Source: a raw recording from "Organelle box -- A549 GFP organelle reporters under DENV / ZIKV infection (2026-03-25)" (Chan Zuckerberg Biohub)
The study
Live A549 human lung adenocarcinoma cells, each well carrying one GFP-tagged organelle marker (NPM1, H2BC21, ACTB, SLC3A2 or G3BP1), were imaged in 3D every 6 h on a spinning-disk confocal, in two uninfected wells, one Dengue-infected and one Zika-infected.

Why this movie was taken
It is one of 9 Zika fields (well D4) with the SLC3A2 marker; the collection allows comparison with 17 uninfected fields (A4, B4) and 9 Dengue fields (C4). Left panel: GFP-tagged SLC3A2, marking plasma membrane, as the archive's maximum projection, which may not span the whole cell depth; gamma 0.7, fixed contrast, bright parts can saturate. Right panel: the same field in label-free phase reconstructed from brightfield, one plane. No channel reports which cells are infected. Scale 0.353 µm per pixel. Four frames, at 0, 6, 12 and 18 h after the first; filming began a few hours after virus was added, with exact delay and dose not given. Cells can move, divide or detach unseen between frames. No added correction for bleaching, drift or focus. Fields of one well may overlap and are not independent replicates. The field was not chosen for what it shows and may be uneventful.

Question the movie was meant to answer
Do cell shape, cell number and the SLC3A2 signal change over 18 h in a Zika-exposed well, and, if so, how does this compare with uninfected and Dengue wells?

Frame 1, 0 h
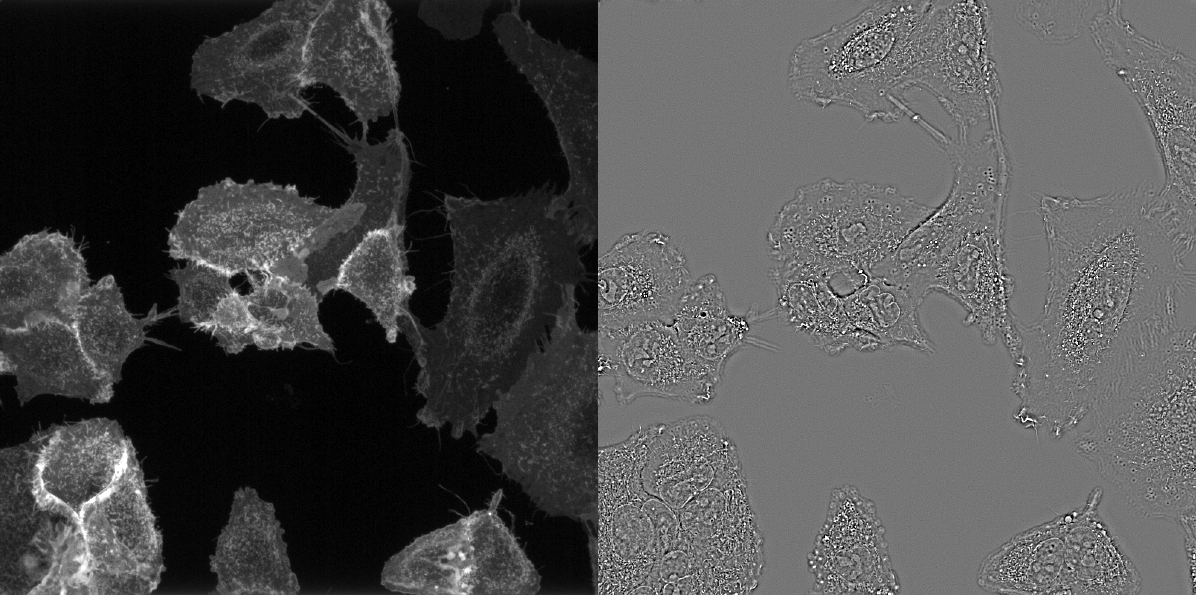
These A549 lung epithelial cells carry GFP on SLC3A2 (CD98 heavy chain), a glycoprotein made in the ER and delivered to the cell surface. From other work, it pairs with light chains such as LAT1 to exchange amino acids, and it binds β1 integrins, linking nutrient supply to adhesion. Zika also depends on the ER, where it makes its proteins and replicates its genome on remodelled membranes. Infection could therefore alter SLC3A2 production or trafficking, or change cell shape and survival, and the next 18 h test this.

At the first time point the cells are spread and attached in small islands with open substrate between them. SLC3A2 outlines whole cells and concentrates where neighbours meet, probably because two lateral membranes stand upright there and add up in projection. Short bright flecks on upper surfaces are probably microvilli or small ruffles, and fine protrusions at free edges are filopodia or retraction fibres. Large flat cells are dimmer than compact ones, which may reflect thinner membrane stacking or differing expression. In phase, nuclei and granular cytoplasm look intact, and no cell is clearly rounded or blebbing. There is no obvious cytopathic effect, but virus was added hours ago and nothing marks infected cells, so early infection remains possible.

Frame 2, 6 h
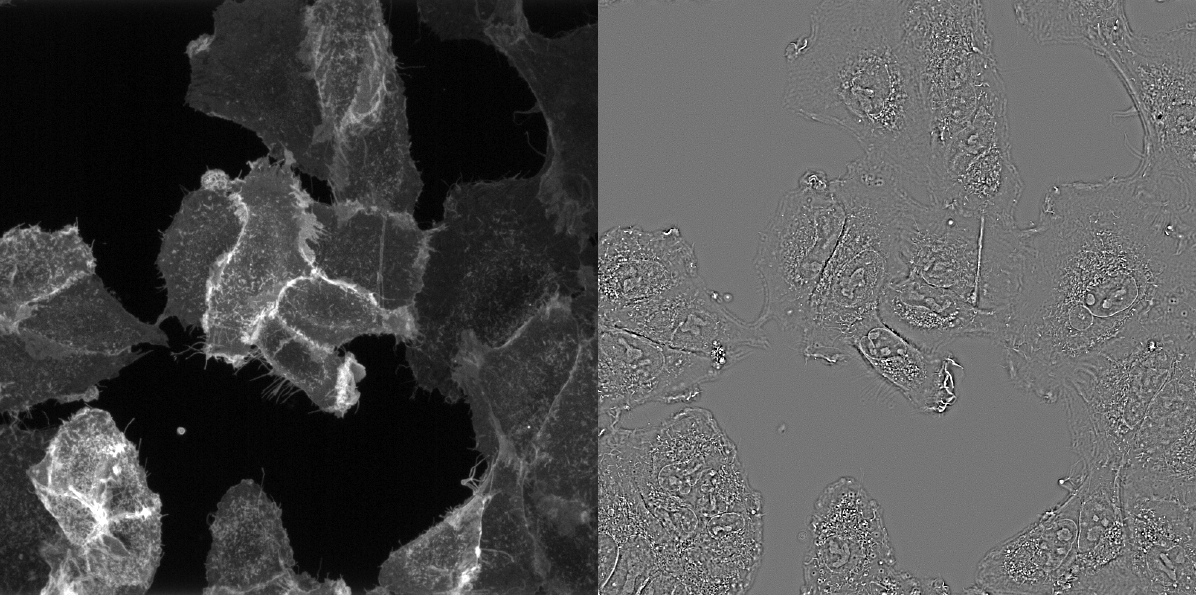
The cells have stayed motile and adhesive, and islands that were linked only by narrow processes now share broad contacts, as cell cover of the substrate rises from about 52% to 64%. The central group has rearranged; it now abuts the cells above it, apart from a small remaining gap, and the large flat cell beside it. Several boundaries carry strong SLC3A2 signal, some as fringed bands where one cell's lamella probably overlaps its neighbour. This fits Rac/Arp2/3-driven protrusion followed by junction formation, as known from other epithelial cells. One small cell at the group's lower margin has a bright, folded ruffle at one end and thin fibres along its side, probably retraction fibres.

Some cells look flatter and dimmer, with sparser surface flecks; the flat cell at the upper edge has lost about a third of its brightness. Spreading may unfold membrane stored in microvilli, as wrinkles do in spreading neutrophils (PMC5575107), or those cells may express less. Field-wide bleaching is unlikely, because typical cell brightness is unchanged and the bright lower-left cluster is slightly brighter. More cells occupy the lower margin, but a 6 h gap cannot separate division from immigration. A small knob on the flat cell at the group's edge may be a bleb or ruffle. Nuclei look intact and there is no widespread rounding, so cytopathic effect is still not evident, although infection is not excluded.

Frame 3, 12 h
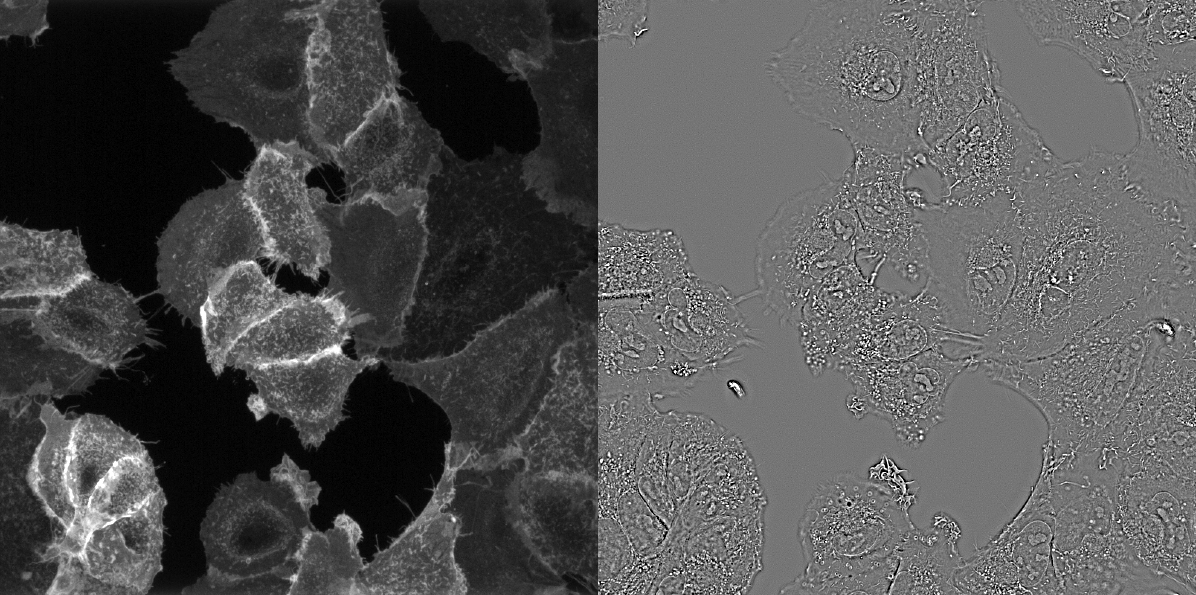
The central group has gained a cell, probably by division. The elongated cell of about 1,420 µm² with one nucleus has been replaced by two cells, one above and one below a new gap, each with a nucleus; their areas, about 860 and 550 µm², and their combined SLC3A2 signal roughly match the earlier cell. Separation of daughters after mitosis would explain the gap and the fibres crossing it, although immigration plus ordinary loss of contact cannot be excluded. The lower daughter, if that is what it is, joins the two older cells beneath it in a trio with strong SLC3A2-rich borders. The gap is local, about 65 µm²; elsewhere spreading continues and cell cover rises from about 64% to 72%.

Most of the central cells now carry denser SLC3A2 flecks. Contraction does not explain this simply: the middle cell of the trio has more flecks on a footprint roughly 40% larger than its likely predecessor's. Renewed microvilli or delivery of membrane and SLC3A2 could contribute. At the lower margin, ruffled lobes extend into open substrate, and one cell shows a dark nuclear region within a brighter ring. Spread cells showed similar rings at 0 h, as do cells in an uninfected field, so the ring probably reflects surface membrane and projection around the raised nucleus; it is not evidence of Zika-induced ER remodelling.

Most cells remain spread with visible nuclei, so there is still no clear cytopathic effect.

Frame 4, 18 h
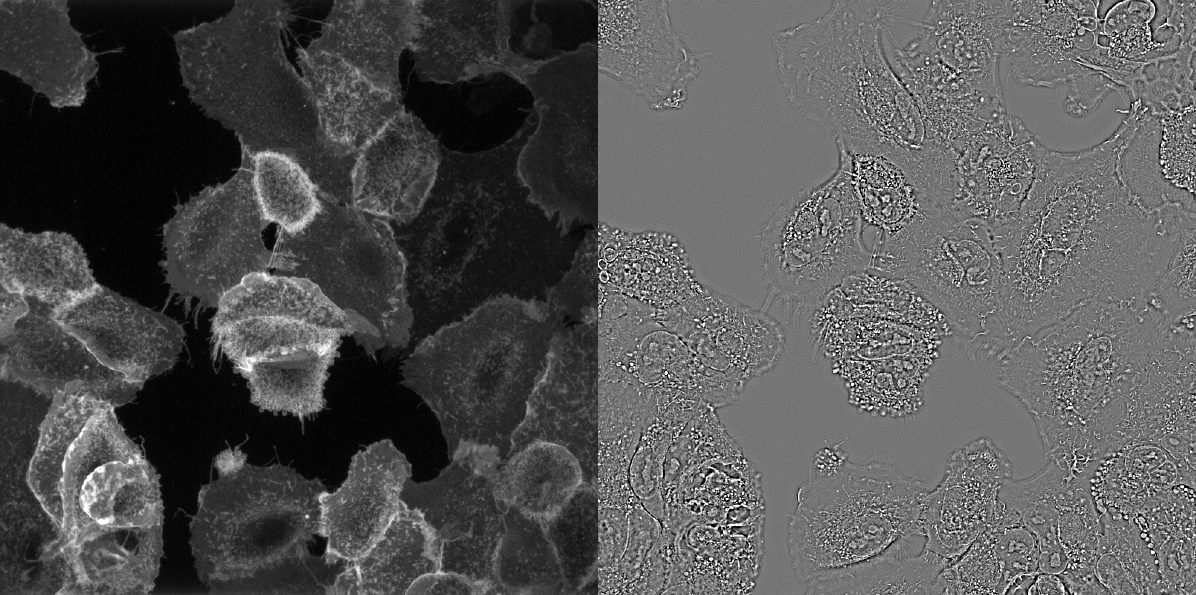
Contraction now dominates in several cells while neighbours keep spreading. The cell above the central trio has halved its footprint, from about 860 to 445 µm², becoming a compact, SLC3A2-bright oval; fibres stretch from it toward the trio, probably retraction fibres marking its former footprint. The trio has lost about a quarter of its area and bears denser surface texture and short projections along its edges. Both brighten per unit area, but their summed projected signal falls, so concentration of existing membrane, probably into microvilli or small blebs, explains the brightening without more SLC3A2. Flat cells have meanwhile narrowed the gap around the oval, and cover reaches about 77%. The lower-margin cell keeps its dark nuclear region within a bright, now broader, surround.

In the lower-left cluster, a rounded, patchily bright body lies where an oval cell was outlined at 12 h; that cell has probably rounded over or against its neighbours, with engulfment or a vacuole as alternatives. In the upper-right corner, a very dim cell that was spread at 12 h now bears a large smooth bulge beside clear rounded profiles, which could be ballooning, vacuoles or cell overlap. Early cytopathic effect is therefore plausible in individual cells. Compaction alone is not a Zika signature, since an uninfected field holds similar compact, fleck-rich, bead-edged pairs at its early times. Phase texture coarsens here and in two other Zika fields while two uninfected fields become smoother or stay level, a suggestive difference that focus or well effects could also produce.

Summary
A549 cells carry SLC3A2 on their surface, where other work shows it pairs with amino-acid transporters and integrins (PMC10562705). Here its signal follows how membrane is folded, stacked and shared as the cells reshape. At 0 h spread cells form islands linked by narrow processes, with SLC3A2 concentrated at contacts. By 6 h protrusion has broadened the central contacts, and several cells are flatter and dimmer. By 12 h one elongated central cell has been replaced by two of matching combined area and signal, probably after division, with a small gap between them; the lower one belongs to a trio with bright shared borders. By 18 h the upper one has contracted to a bright oval of half its former footprint, and the trio is about a quarter smaller and fringed with short projections. Neighbours keep spreading, so cell cover rises throughout, from about 52% to 77%. Most cells remain attached, without widespread rounding or loss.

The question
Partly. Cell shape changes clearly: spreading to 12 h, then compaction of some cells at 18 h while cover still grows. Nuclei counted by eye rise from roughly 20 to over 30, through division, immigration or both. Typical SLC3A2 brightness is almost constant (about 3% lower at 18 h), so neither general loss nor bleaching is apparent; compacting cells brighten per area while their summed signal falls. Comparison fields show no Zika-specific change in growth or SLC3A2: cover rises in two uninfected fields (52 to about 83% and 90%) and two other Zika fields, and less in one Dengue field (48 to 62%), while median brightness drifts from about 10% down to 30% up without separating the groups. Phase texture is the one suggestive difference: from 6 to 18 h coarse texture increases in all three Zika fields and the Dengue field but decreases in the uninfected ones. With few fields, one Zika and one Dengue well and unmarked infection, this is not proof. Absence of cell loss does not exclude infection, since wild-type A549 cells kept their confluency for six days after low-dose Zika in other work (PMC7349056).

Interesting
First, at 18 h a rounded SLC3A2-bright body lies in the lower-left cluster, where an oval cell was outlined before, and a dim cell at the upper right bears a large bulge beside clear rounded profiles. They could be rounding, overlapping or ballooning cells, or vacuoles; Zika causes vacuolation in human myoblasts (PMC7508361). Confidence is low. Z-stacks, dextran uptake, a death dye and viral envelope staining would separate these.

Second, the trio compacts together while keeping its shared borders, as nearby flat cells spread. Junctions may couple contraction locally, or these cells may share a state such as infection; similar compact pairs in an uninfected field show that infection is not required. I am confident of the compaction, not its cause. Frequent imaging with E-cadherin and myosin markers, a ROCK inhibitor and infection staining would test it.

Third, compact cells are usually brighter than flat ones. The 18 h compaction fits membrane concentration rather than new protein, but at 12 h a spreading trio cell also gained flecks, so folding is not simply set by footprint; confidence is moderate. Summed SLC3A2 per cell from full stacks, beside an inert membrane dye, would distinguish folding from expression.

